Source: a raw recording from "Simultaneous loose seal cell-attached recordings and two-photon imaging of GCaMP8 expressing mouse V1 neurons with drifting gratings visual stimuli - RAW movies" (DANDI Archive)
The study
Layer 2/3 neurons of mouse primary visual cortex express a calcium sensor from an injected AAV (synapsin promoter). Under light anaesthesia, cell bodies and neuropil are imaged by two-photon microscopy while a loose-seal pipette records one neuron's action potentials and full-field gratings are shown to the opposite eye. The study asks how quickly and reliably fluorescence reports action potentials.

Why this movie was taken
It is one of many recordings made to test sensor variants. Here the sensor is jGCaMP8f (brighter as calcium rises), in male mouse 478410, about 120 µm deep. Top panel: fluorescence. Bottom panel: dF/F of the same field, from -9.9% (black) to +100% (white), against each pixel's 25th percentile in this clip. The recorded putative pyramidal neuron is about 41% from the left and 53% from the top of each panel. Pixels 0.42 µm; 201 frames over 0-32.8 s, each averaging 20 raw frames (122 Hz), about 0.16 s, so faster changes are blurred. Lightly smoothed; no motion or bleaching correction. Gratings (0.05 cycles/degree, 1 Hz): 315° 1.8-3.8 s, 135° 5.8-7.8 s, 135° 9.8-11.8 s, 360° 13.8-15.8 s, 45° 17.8-19.8 s, 90° 21.8-23.8 s, 270° 25.8-27.8 s, 315° 29.8-31.8 s. The view may be rotated or mirrored.

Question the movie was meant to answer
Does fluorescence change in the recorded neuron, other cell bodies or neuropil, where and when, and how does any change relate to the gratings and to the recorded neuron's firing?

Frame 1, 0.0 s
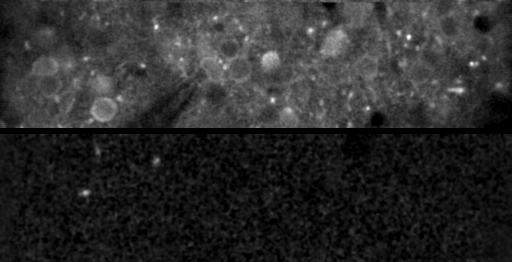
This is layer 2/3 of mouse visual cortex, where pyramidal cells and interneurons integrate input arriving through a dense neuropil of axons and dendrites. An action potential opens voltage-gated calcium channels; calcium enters, binds jGCaMP8f and brightens it until pumps and buffers restore rest. In the neuropil, presynaptic spikes and synaptic input can do the same locally. Many somata appear as rings because the sensor stays in the cytoplasm, out of the nucleus. A few are filled throughout, either cut above or below the nucleus or, possibly, with sensor inside it. Round dark gaps are probably vessels in cross-section. The unlabelled pipette makes a dark oblique shadow ending at the recorded neuron, a dim ring. Its spikes will test how faithfully calcium reports firing, while gratings test which orientations drive it and its neighbours.

The screen shows no grating yet, and the network is mostly at rest: the recorded neuron and the other somata, including the bright ones, sit near their own baselines in dF/F, so their brightness reflects sensor content or resting calcium. Three small spots are elevated, two matching bright puncta in the neuropil. These are probably boutons or short stretches of axon or dendrite, spontaneously active without stimulation.

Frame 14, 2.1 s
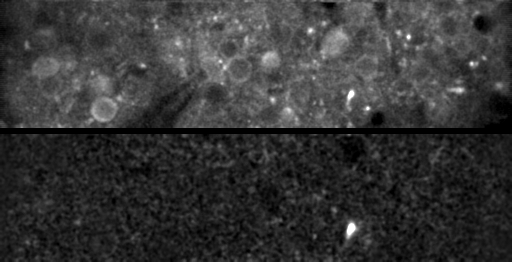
A neuron at the far left fired spontaneously, probably in a burst, more than a second before the first grating. By 0.7 s calcium had surged through its soma and into a process, brightest in the cytoplasmic rim, averaging nearly +90% dF/F over the soma and exceeding +100% at its rim. It fell to about a third of that by 1.0 s, as buffering and extrusion lowered calcium and this fast sensor released it. The decline was not smooth: the soma brightened again at 1.3 and 1.6 s, so the neuron probably fired a few more spikes rather than simply clearing one load. The fading glow is centred on the cell, perhaps because calcium clears more slowly from the nucleus, which would require some sensor there. The bright ring-shaped soma nearby also rose briefly at 1.3 s, by about 20%.

The 315° grating has now been on for about 0.3 s, and a short, elongated neuropil element, probably a bouton or piece of neurite, is strongly active. It was already raised weakly from 1.5 s, before the grating, so one event cannot establish visual drive. Another punctum, already active at 0 s, brightened again at 0.7 and 1.5 s, consistent with intermittent spontaneous firing. The recorded neuron remains near baseline, with no sign of a burst.

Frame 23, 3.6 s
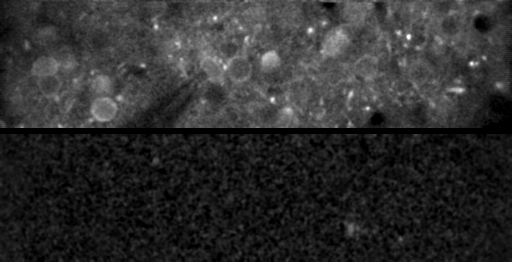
The short neuropil element stays strongly active through the first part of the 315° grating, then lets its calcium fall and fires again. Its signal is saturated or nearly so from 2.1 to 2.8 s, falls to about 40% by 3.1 s, surges to saturation at 3.3 s and is down again at 3.6 s. Such a sustained rise probably needs repeated calcium entry, because a fast sensor like jGCaMP8f would not hold a single brief event this long. The return after roughly a second could reflect the 1 Hz grating cycle, but two bouts, and its weak activity before the stimulus, do not prove that. A fainter glow beside it outlasts the peaks, perhaps from a connected neurite partly out of focus.

The neuropil as a whole also lifts, too shallowly to see by eye: its average climbs by about 7 percentage points of dF/F within 0.7 s of grating onset, in every quarter of the field, and is back down by 3.6 s. That timing fits a pooled visual input, although slight focus shifts can add to it. A few other puncta brighten briefly, including a bouton-like element at the far right at 3.3 s. The recorded neuron shows no transient beyond this shared lift. Brief dark patches over bright somata probably reflect small tissue movement rather than inhibition.

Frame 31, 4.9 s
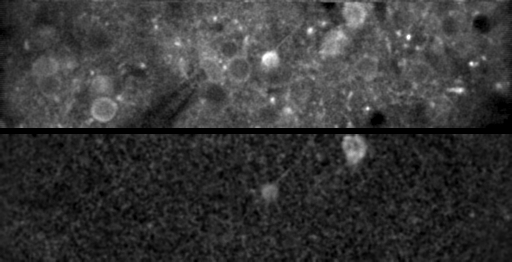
Two neurons fire between gratings, over a second after the 315° stimulus ended, so this looks like spontaneous network activity, although a delayed after-effect cannot be excluded. At 4.9 s a soma at the top edge rises sharply from near baseline within about one frame, its cytoplasm brighter than its nucleus, as expected when spikes let calcium in through the membrane. The bright, filled soma near the centre rises more modestly, to about 30%, together with a thin process, probably a dendrite invaded by the spikes. It had glowed faintly at 3.8 and 4.3 s, suggesting weak earlier firing. Shared input could explain the coincidence, but one event is not proof; the neuropil average lifts by only a few percent at the same time.

Earlier, an elongated, bouton-like element at right flared for a single frame at grating offset (3.8 s). The short element that was active during the grating fired once more at 3.9 s and then decayed. Two other thin neurites lit up at 4.1 s and faded by 4.4 s. The recorded neuron shows no clear transient.

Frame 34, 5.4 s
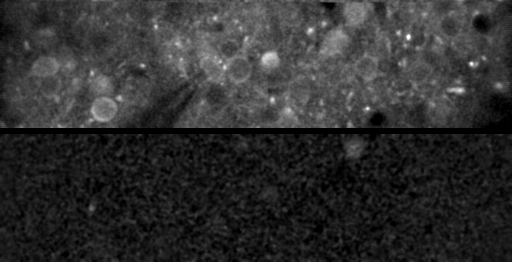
The top-edge neuron's calcium kept climbing after 4.9 s, saturating the dF/F display by 5.1 s, then dropped steeply by 5.2 s and left a weak glow at 5.4 s. This looks like one brief burst. jGCaMP8f rises within milliseconds, so the two-frame climb probably reflects further spikes, or a burst that began late in the 4.9 s average. The fall shows pumps and buffers lowering calcium within a few tenths of a second once firing stopped. The rim no longer stands out during the decay, perhaps because calcium around or within the nucleus clears more slowly.

The central neuron was already declining at 5.1 s and is almost at rest by 5.4 s. Its process dimmed sooner than its soma, as expected where a thin dendrite has more membrane for extrusion per unit volume. Its event peaked earlier than its neighbour's, so the two overlapped without being tightly synchronous.

A punctum near the bright ring-shaped soma at left activates at 5.4 s, before the 135° grating. The recorded neuron stays near baseline.

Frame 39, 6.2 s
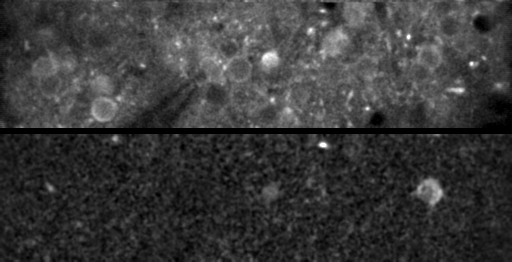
The 135° grating has been on for about 0.4 s, and a sparse subset of cells and neurites is now active, consistent with visual drive. The top-edge neuron had returned to baseline by 5.7 s, leaving the somata quiet just before onset. By 5.9 s calcium rises modestly in the central filled neuron, with a thin oblique process faintly lit, probably its dendrite. It holds that level through 6.2 s, suggesting continued low-rate firing, but it also fired without a stimulus, so one response proves little.

A soma at right, barely visible at rest, follows at 6.1 s and is still climbing at 6.2 s. Its cytoplasmic rim and the stubs of proximal processes brighten, as expected if successive spikes add calcium faster than it is cleared. A bouton-like punctum near the top edge saturates from 6.1 s, while the elongated element at right brightens only briefly at 6.1 s. The short element that responded during the 315° grating is only faintly raised.

The recorded neuron shows no clear transient. The neuropil average has lifted by a few percent since onset, again too shallow to stand out by eye.

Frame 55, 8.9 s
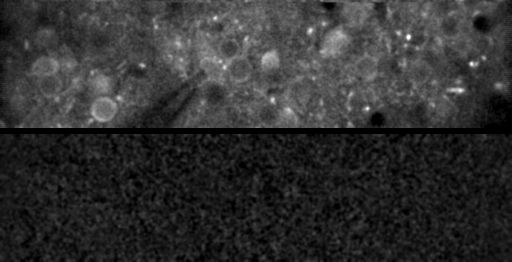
The somatic response to 135° proves brief: the right soma and the central filled neuron are nearly back to baseline by 6.7 s, with the grating on until 7.8 s. Their spiking must have stopped or become too sparse to keep calcium up, letting buffering and extrusion clear it. An onset-weighted response, adaptation or inhibition could explain this, and so could chance firing.

The short neuropil element does the opposite. Nearly silent between the gratings, it flickers from 6.4 s and climbs in repeated small peaks to about 50% at 7.7 s, then falls once the grating ends. It was also active during 315°, which is the opposite direction on the same orientation axis, so it is becoming a candidate for orientation-tuned input.

Late in the grating other somata take turns. The top-edge neuron rises modestly at 7.5 s, and a ring-shaped soma near the bright ring at left fires at 7.7 s, its cytoplasm brightest. After offset, a soma at the far right edge rises at 8.2 s, and at 8.4 s a neurite at right lights up as a bright swelling with a thin tail, perhaps a bouton on its axon. The large filled soma glows only faintly.

By 8.9 s the field is quiet. The recorded neuron shows no clear transient throughout.

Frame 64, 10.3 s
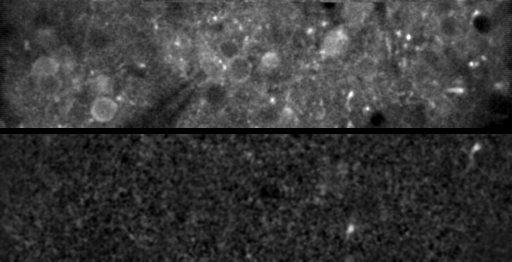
The far-left neuron, probably the one that fired at 0.7 s, is active again before the second 135° grating. Its soma rises modestly at 9.0-9.2 s, falls close to baseline by 9.3 s, then rises weakly at 9.5 s and more strongly, to about 35%, by 9.8 s, when the neighbouring process brightens too. This suggests repeated spikes or short bursts, with the later one adding calcium faster than it is cleared; by 10.2 s little remains. Firing before the stimulus, and again so close to onset at 9.8 s, points to spontaneous activity rather than tuning to 135°.

About 0.5 s into the grating, activity is mainly in two neurites. One is a swelling with a thin tail beside a vessel at upper right, faintly active at 10.2 s. The other is the same short element that was active during the 315° and first 135° gratings: at baseline just before onset, it rises to about 25% at 10.0 s and 50% at 10.3 s. A third response on the same orientation axis strengthens the case that it carries visually driven input. The right soma that responded to the first 135° grating shows no comparable rise, and the large filled soma glows only faintly, so a reliable somatic response to 135° looks less likely. The recorded neuron shows no clear transient.

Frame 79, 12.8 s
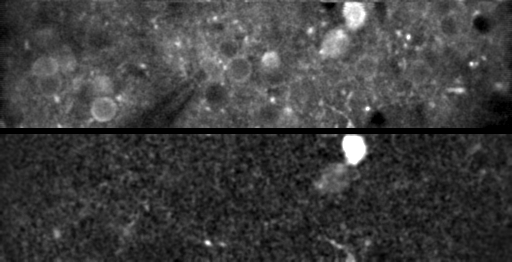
The second 135° grating leaves most somata quiet, but it drives the short neuropil element throughout. Its calcium is raised from 10.3 to 11.0 s, peaks near 75% at 10.8 s, falls to about 15% by 11.2 s and climbs again to nearly 80% at 11.8 s, then collapses as the grating ends. Two bouts about a cycle apart, as in the first 315° grating, would fit locking to the 1 Hz drift, although the sampling is coarse.

The strongest somatic event follows offset at 11.8 s. The top-edge soma, at baseline at 12.0 s, jumps above 90% by 12.3 s, about 0.5 s after offset, and saturates the dF/F display from 12.6 to 12.8 s, as expected if continued spiking brings calcium in faster than it is cleared. This is probably the neuron that burst at 4.9 s. It showed no burst after the first 135° grating, so a reliable offset response is not established. Just before it, at 12.1 s, the punctum beside the bright ring-shaped soma and a soma in the lower left corner flare briefly.

The adjacent large filled soma glowed through the grating, fell by 12.0 s, then rose to about 30% with its neighbour. Its brightest spot lies away from that neighbour, arguing against stray light alone. A thin process at the lower edge lights up too, perhaps a dendrite. The recorded neuron shows no clear transient.

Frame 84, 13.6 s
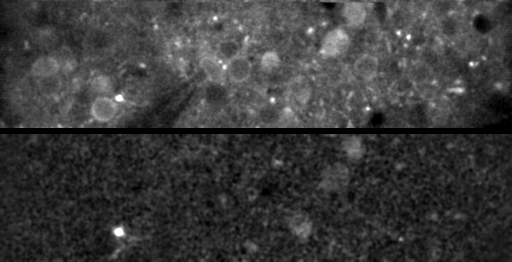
The top-edge neuron stops its burst and clears its calcium while other cells and neurites fire one after another, all before the 360° grating, so this is ongoing activity. Its soma still saturates dF/F at 13.0 s, drops sharply by 13.1 s and fades slowly to a weak glow at 13.6 s. This tail outlasts the one after 5.1 s, perhaps because a longer burst loaded more calcium or a few spikes continue. The large filled soma declines too.

A far-left soma rises modestly at 13.0 s and is nearly down by 13.1 s, when two short neurites at lower right flare for a single frame. The punctum beside the bright ring-shaped soma saturates at 13.4 and 13.6 s with thin attached branches, perhaps a swelling on an active axon, while a soma at lower centre-right, faint at rest, rises weakly. The lower-edge process fades by 13.3 s and returns at 13.4 s, so it need not belong to the top-edge neuron.

The recorded neuron's ring looks clearer, but its dF/F stays near baseline, so a slight focus shift is likelier than firing.

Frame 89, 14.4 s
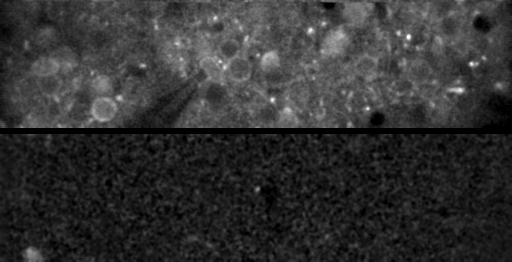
A soma at the lower left corner, dark in dF/F when the 360° grating began at 13.8 s, has risen strongly by 14.1 s, peaks near 14.3 s and is already falling at 14.4 s. This suggests a short burst, then calcium clearance as firing slows. Its onset about 0.3 s into the grating is compatible with visual drive, but this is one trial amid spontaneous activity. At 14.3 s an irregular patch around the elongated element at right flares for a single frame, perhaps a few boutons or a dendritic stretch.

The earlier events are ending: the punctum beside the ring-shaped soma fades from saturation at 13.6 s to a trace at 13.9 s, and the top-edge neuron's long tail disappears by 14.3 s. Thin neurites light up only at 13.8 s, too early for a visual response. Some may have fired, but a dark patch over the central filled soma suggests focus also shifted. The recorded neuron shows no clear transient, and neuropil no broad rise.

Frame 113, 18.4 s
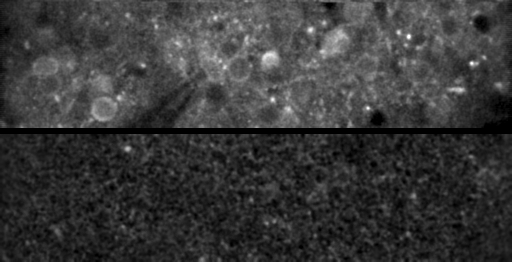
The lower-left neuron now looks like the best somatic candidate so far for visual drive. Its calcium falls to about 20% at 14.6 s, surges again to nearly 60% at 14.9 s, and is raised a third time, at about 30%, at 15.7-15.9 s, clearing by about 16.2 s once the 360° grating ended at 15.8 s. Repeated bouts confined to one grating suggest drive, but their unequal spacing shows no clear locking to the 1 Hz cycle, and one trial cannot prove tuning.

Another neuron fires sharply. The ring-shaped cell beside the recorded neuron goes from baseline to about 60% in one frame at 15.3 s, 1.5 s into the grating, its cytoplasm far brighter than its nucleus. It halves within 0.3 s, the nuclear region fading last, which is what one brief burst should look like. The central filled neuron rises with its process at 14.9 s and again around grating offset; the top-edge neuron rises modestly at 15.1 s.

Between gratings, the far-left neuron bursts at 17.5 s, reaching about 70% with a process lit, and is mostly cleared by 17.7 s. The two short neurites at lower right that flared together at 13.1 s do so again at 17.2 s, as boutons of one axon would. About 0.6 s into the 45° grating only a punctum at upper left stands out. The recorded neuron shows no clear transient, although its neighbour has just fired.

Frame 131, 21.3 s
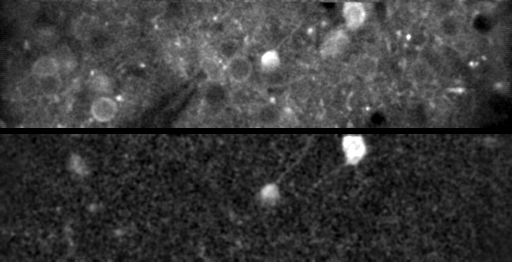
The 45° grating evokes little somatic firing, and the strong activity again comes after it ends, at 19.8 s. During the grating, the large filled soma glows faintly at 18.9 s and the central filled soma at 19.5-19.8 s. The far-left neuron then fires at 20.2 s, and the top-edge neuron bursts twice. Its soma climbs from 30% at 20.3 s to about 85% at 20.7 s, falls to 35% by 21.2 s and nearly saturates again at 21.3 s. The central soma rises with both bursts, to about 40% and then 60%. At 21.3 s each has a thin oblique process lit, probably a dendrite invaded by back-propagating spikes.

This pair has now been active together several times, and two joint surges only about 0.7 s apart strengthen the case for shared input or a rhythmic network state. Their amplitudes differ, so the input is not simply common. The top-edge neuron's large bursts have so far all fallen between gratings, starting 0.5-1.1 s after offsets of different orientations, so it does not look tuned, but spontaneous firing and an after-effect both remain possible.

An upper-left soma rises from 20.8 s and peaks at about 60% at 21.2 s, and the punctum beside the bright ring-shaped soma flares at 21.0 s. The recorded neuron shows no clear transient.

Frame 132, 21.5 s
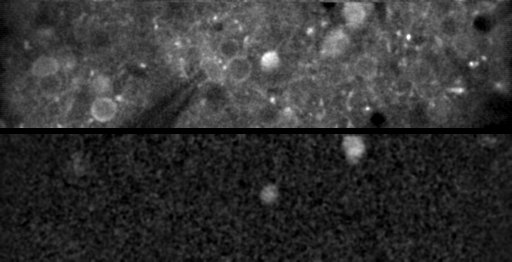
The top-edge and central neurons stop bursting, or nearly so, within the same 0.16 s, and their calcium is already being cleared. This happens about 0.3 s before the 90° grating, so the stimulus cannot have ended it. The top-edge soma drops from saturation to a moderate level, the central soma falls by a smaller amount, and the upper-left soma fades to a trace. Ending together fits a shared drop in input, perhaps the close of a network "up" state under light anaesthesia, but the 0.16 s averages cannot show tight synchrony.

The thin processes go dark while both somata still glow, again as expected if dendrites extrude calcium faster. Within the somata, the top-edge neuron's bright rim and the central neuron's bright cap even out into a more uniform glow. Cytoplasmic calcium probably falls first, leaving a slower signal around or within the nucleus.

The recorded neuron and the neuropil stay near baseline.

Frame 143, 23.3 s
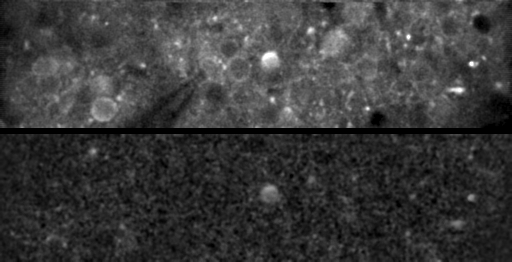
The network falls almost silent as the 90° grating begins, and its first 1.2 s drives no clear somatic response. The central neuron has nearly cleared its calcium by 21.8 s, while the top-edge soma, which started from a larger load, keeps a weak glow until about 22.1 s. A ring-shaped soma at right glows faintly at 21.8 s, too weakly to separate sparse firing from a focus shift. Otherwise only isolated neuropil elements flash, a bright one at 22.0 s and two at 22.6 s, one at the far left and one at the lower edge, probably firing independently. The short element that followed the 135° and 315° gratings stays silent, which supports its preference for that axis.

At 23.1 s, about 1.3 s into the grating, the central neuron jumps from baseline to about 40% in one frame, with its thin process lit, and stays there at 23.3 s, while the top-edge soma remains at baseline. It can therefore fire without its partner, so their shared input is at most partial. The late onset and its earlier spontaneous events make reliable 90° drive doubtful. A few puncta and the elongated element at right rise too, and the neuropil average is up by a few percent, but the recorded neuron shows no clear transient.

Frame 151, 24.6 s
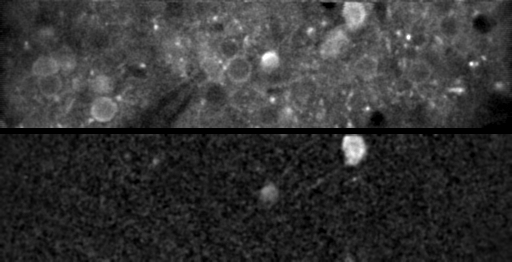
The top-edge neuron bursts again between gratings, about 0.8 s after the 90° stimulus ended at 23.8 s. It is near baseline at 24.4 s and averages above 75% at 24.6 s. Strong bursts have now followed four of six gratings, starting 0.5-1.1 s after offset, so a delayed, orientation-independent after-effect or rebound is worth considering, though spontaneous bursting could still produce this.

The central neuron stays moderately active until offset, then clears its calcium by 24.4 s and rises again with its neighbour, as thin oblique processes, probably dendrites, light up faintly. This renewed pairing supports partly shared input.

Late in the grating, at 23.5 s, a long neurite crossing the field flashes for about one frame, suggesting spikes along an axon or dendrite. A lower-edge structure, possibly a soma tip or dendrite, saturates around offset and is nearly down by 24.1 s. The recorded neuron shows no clear transient.

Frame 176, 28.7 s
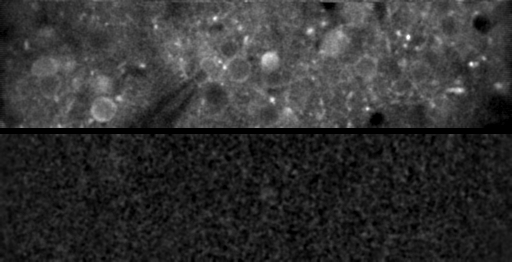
The top-edge neuron carries its bursting into a grating for the first time. After 24.6 s its calcium falls to about 30%, surges again to 60% at 25.3 s, and is at baseline at 25.9 s as the 270° grating begins. It then bursts at 26.2-26.4 s, reaching nearly 80%, and decays by 27.2 s. The central neuron rises with each of these three events. Surges 0.7-1 s apart in both cells fit a shared, rhythmic input, and the third surge means that large top-edge bursts are not confined to the gaps between stimuli.

The central neuron is also the stronger candidate for visual drive here. At baseline until 26.1 s, it peaks near 80% at 26.4 s with its process lit, rises a second time to 65% at 26.9-27.1 s and a third time to about 40% at 27.9 s, and is almost at rest by 28.7 s. If 90° and 270° are opposite directions of the same orientation, both of its late responses would fit one orientation preference. However, it fires about as strongly without stimuli, and here it fires jointly with a cell that shows no orientation preference.

After offset, a patch at upper left and then several short neurites on the left flash at 28.2-28.4 s. The short element that followed 135° and 315° stays silent. The recorded neuron shows no clear transient.

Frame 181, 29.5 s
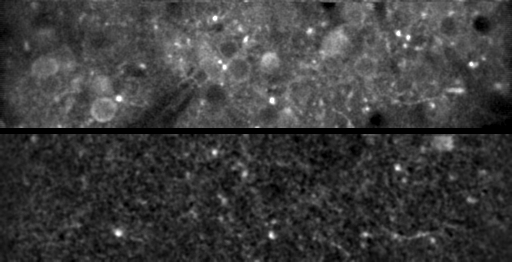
The brain probably moved slightly in depth, bringing a different slice of neuropil into focus, so the sudden "activity" just before the 315° grating is mostly not firing. At 28.9 s the somata are quiet, the central neuron having cleared its last faint glow. From 29.4 to 29.5 s puncta across the field and long beaded neurites at lower right sharpen together, while several ring-shaped somata blur. Sideways displacement is far too small to explain this. Breathing or a brief body movement under light anaesthesia could do it.

Some boutons are probably firing as well. Two small spots next to the elongated element at right flash together at 29.2 s and are back down by 29.4 s, before the focus shift peaks. The same two flashed together at 8.5, 14.3 and 15.9 s, so they are probably boutons of one axon rather than a displaced image. The punctum beside the bright ring-shaped soma jumps only at 29.5 s.

A soma-sized patch at the upper right edge rises at 29.2 s, dips and returns; it may be a cell firing or one drifting into focus. The recorded neuron's slight lift matches the surrounding neuropil, so it is not a transient of its own.

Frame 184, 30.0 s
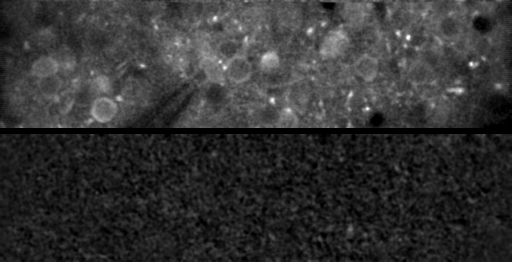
The tissue settles back to its usual depth, which supports reading most of the 29.5 s "activity" as movement. From 29.7 to 30.0 s the scattered puncta and the long beaded neurite fade together while ring-shaped somata, including the one beside the recorded neuron and another at centre-right, sharpen again. Independent axons would be unlikely to switch off in step with refocusing.

The punctum beside the bright ring-shaped soma behaves differently: it is strong at 29.5 s and nearly back to baseline at 29.7 s, while many other puncta are still raised. That favours a brief calcium transient in a bouton, though a small structure could also leave focus sooner. The soma-sized patch at the upper right edge declines more slowly, still about 25% at 29.8 s, so calcium clearance and refocusing remain hard to separate.

The 315° grating has now been on for about 0.2 s. The recorded neuron and other somata show no clear response. The short element that was active during the earlier 315° and 135° gratings is raised by about 20% from 29.8 s, faintly enough that it could be a first sign of drive or a residue of the movement.

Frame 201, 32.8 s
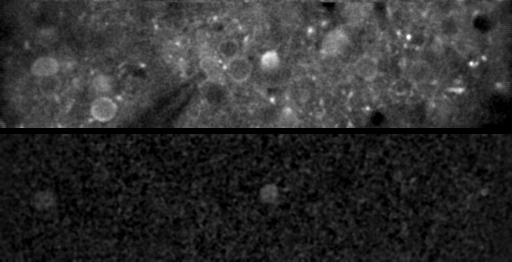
The short neuropil element responds to the 315° grating again. It rises to about 50% at 30.2-30.7 s, falls, returns to 40% at 31.3 s and drops as the grating ends. It has now been active in all four gratings on the 135°/315° axis and nearly silent in the other four, so it probably belongs to an orientation-tuned neuron, the clearest visual drive in this field.

The central neuron fires late in the same grating, and its calcium outlasts it. Its soma glows weakly at 31.0 s and rises to nearly 50% at 31.5-31.8 s, when thin oblique processes light up, probably dendrites invaded by spikes. They are dark by 31.8 s while the soma stays bright. It brightens again at 32.1 s, after offset, which points to continued sparse firing. It stayed quiet during the first 315° grating, so this weakens its possible 90°/270° preference; broad, variable drive or network state also fits.

The top-edge neuron rises only to about 15% at 31.5 s and 20% at 32.1 s, with no burst by 32.8 s. Strong bursts followed four of the first seven gratings, so an offset response looks unreliable, although the clip ends only 1 s after this one. The far-left soma fires at 32.6 s and is fading by 32.8 s. Scattered puncta at 30.5 s may be residual movement.

The recorded neuron shows no clear transient, consistent with the pipette recording, which detected no action potentials in this clip.

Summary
Layer 2/3 neurons integrate synaptic input and fire. Spikes open calcium channels, jGCaMP8f brightens as it binds calcium, and buffers and pumps then restore rest. Over 33 s, activity was sparse: a few somata and scattered puncta, probably boutons or pieces of neurite, rose mostly at different times. A far-left neuron fired spontaneously (0.7, 9.8, 17.5, 20.2, 32.6 s). The top-edge neuron burst strongly at 4.9-5.1, 12.3-13.0, 20.5-20.7, 21.3, 24.6, 25.3 and 26.2-26.4 s, the last inside the 270° grating, and lost much of its signal within a few tenths of a second when bursts ended. The central filled neuron often joined it, but was also active alone during the 90° (23.1 s) and final 315° (31.5 s) gratings. A right-hand soma rose during the first 135° grating (6.1-6.2 s); a lower-left soma rose three times (14.1-15.9 s) and a ring-shaped cell beside the recorded neuron fired once (15.3 s) around the 360° grating. One short neurite was active in every 135° and 315° grating. Around 29.2-29.7 s, scattered brightening was mostly a focus shift. By 32.8 s only the central soma and, weakly, a far-left soma remained raised.

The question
The movie answers much of this. The recorded neuron shows no transient: its small fluctuations follow the surrounding neuropil (correlation about 0.8), and the pipette recording detected no action potentials in this clip, so fluorescence and electrical record agree. The clip therefore cannot show how well fluorescence reports its spikes. Isolated spikes were barely above noise at this averaging in another jGCaMP8f recording, so flat fluorescence alone would not have proved silence.

Other cell bodies change clearly, but their relation to the gratings is weak. The lower-left soma (14.4 s, 360°), the right soma (6.2 s, 135°) and the central neuron (23.3 s, 90°; 26.4 s, 270°) are candidates, but the right soma did not repeat at the second 135°, and the central neuron was on average no more active during gratings than between them. In other work only about half of superficial layer 2/3 neurons respond to gratings (PMC7092962), so quiet somata are not surprising. The neuropil average lifted by about 7 points within 0.7 s of the first 315° grating and by 2-5 points with both 135° gratings and 45°, but not with 360°, 90° or the last 315°, and it drifted as much without stimuli. Neuropil responses under light anaesthesia are usually more reliable than those of cells (PMC5519560), so some of this is probably visual, mixed with focus shifts.

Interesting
First, the short neurite averaged 69, 20, 37 and 27% dF/F in the 315°, 135°, 135° and 315° gratings and at most 3% in the other four. Picking those four of eight by chance has odds of 1 in 70. Opposite directions on one axis suggest orientation tuning, and its bouts roughly a cycle apart suggest possible 1 Hz modulation. Confidence is moderate, because it was one element chosen after looking, and it also flickered before the first grating. More repeats of all directions would test it.

Second, the top-edge and central neurons were repeatedly active together (correlation 0.37, higher than at any tested time shift), with joint surges 0.7-1 s apart around 20.5-21.3 and 24.6-26.4 s, yet each also rose without the other. Partly shared input or a slow network rhythm could explain this. The top-edge bursts began 0.5-1.1 s after four of seven gratings, but another fell inside a grating, and its excess between gratings is no greater than chance, so an offset response is weakly supported. I am fairly sure of the co-activity, not its cause; paired recordings or local field potential would test it.

Third, probable dendrites went dark while their somata still glowed (21.5, 31.8 s), and in the top-edge and ring-shaped cells the cytoplasmic rim fell below the centre during decay. Calcium crosses the nuclear envelope freely in hippocampal neurons (PMC1950097), so a slow centre more likely reflects distance from membrane pumps, or out-of-focus cytoplasm, than a barrier. Confidence is moderate for the timing and low for the mechanism, because thin processes are close to noise. Motion-corrected fast imaging with nucleus-targeted or nucleus-excluded sensors could test it.

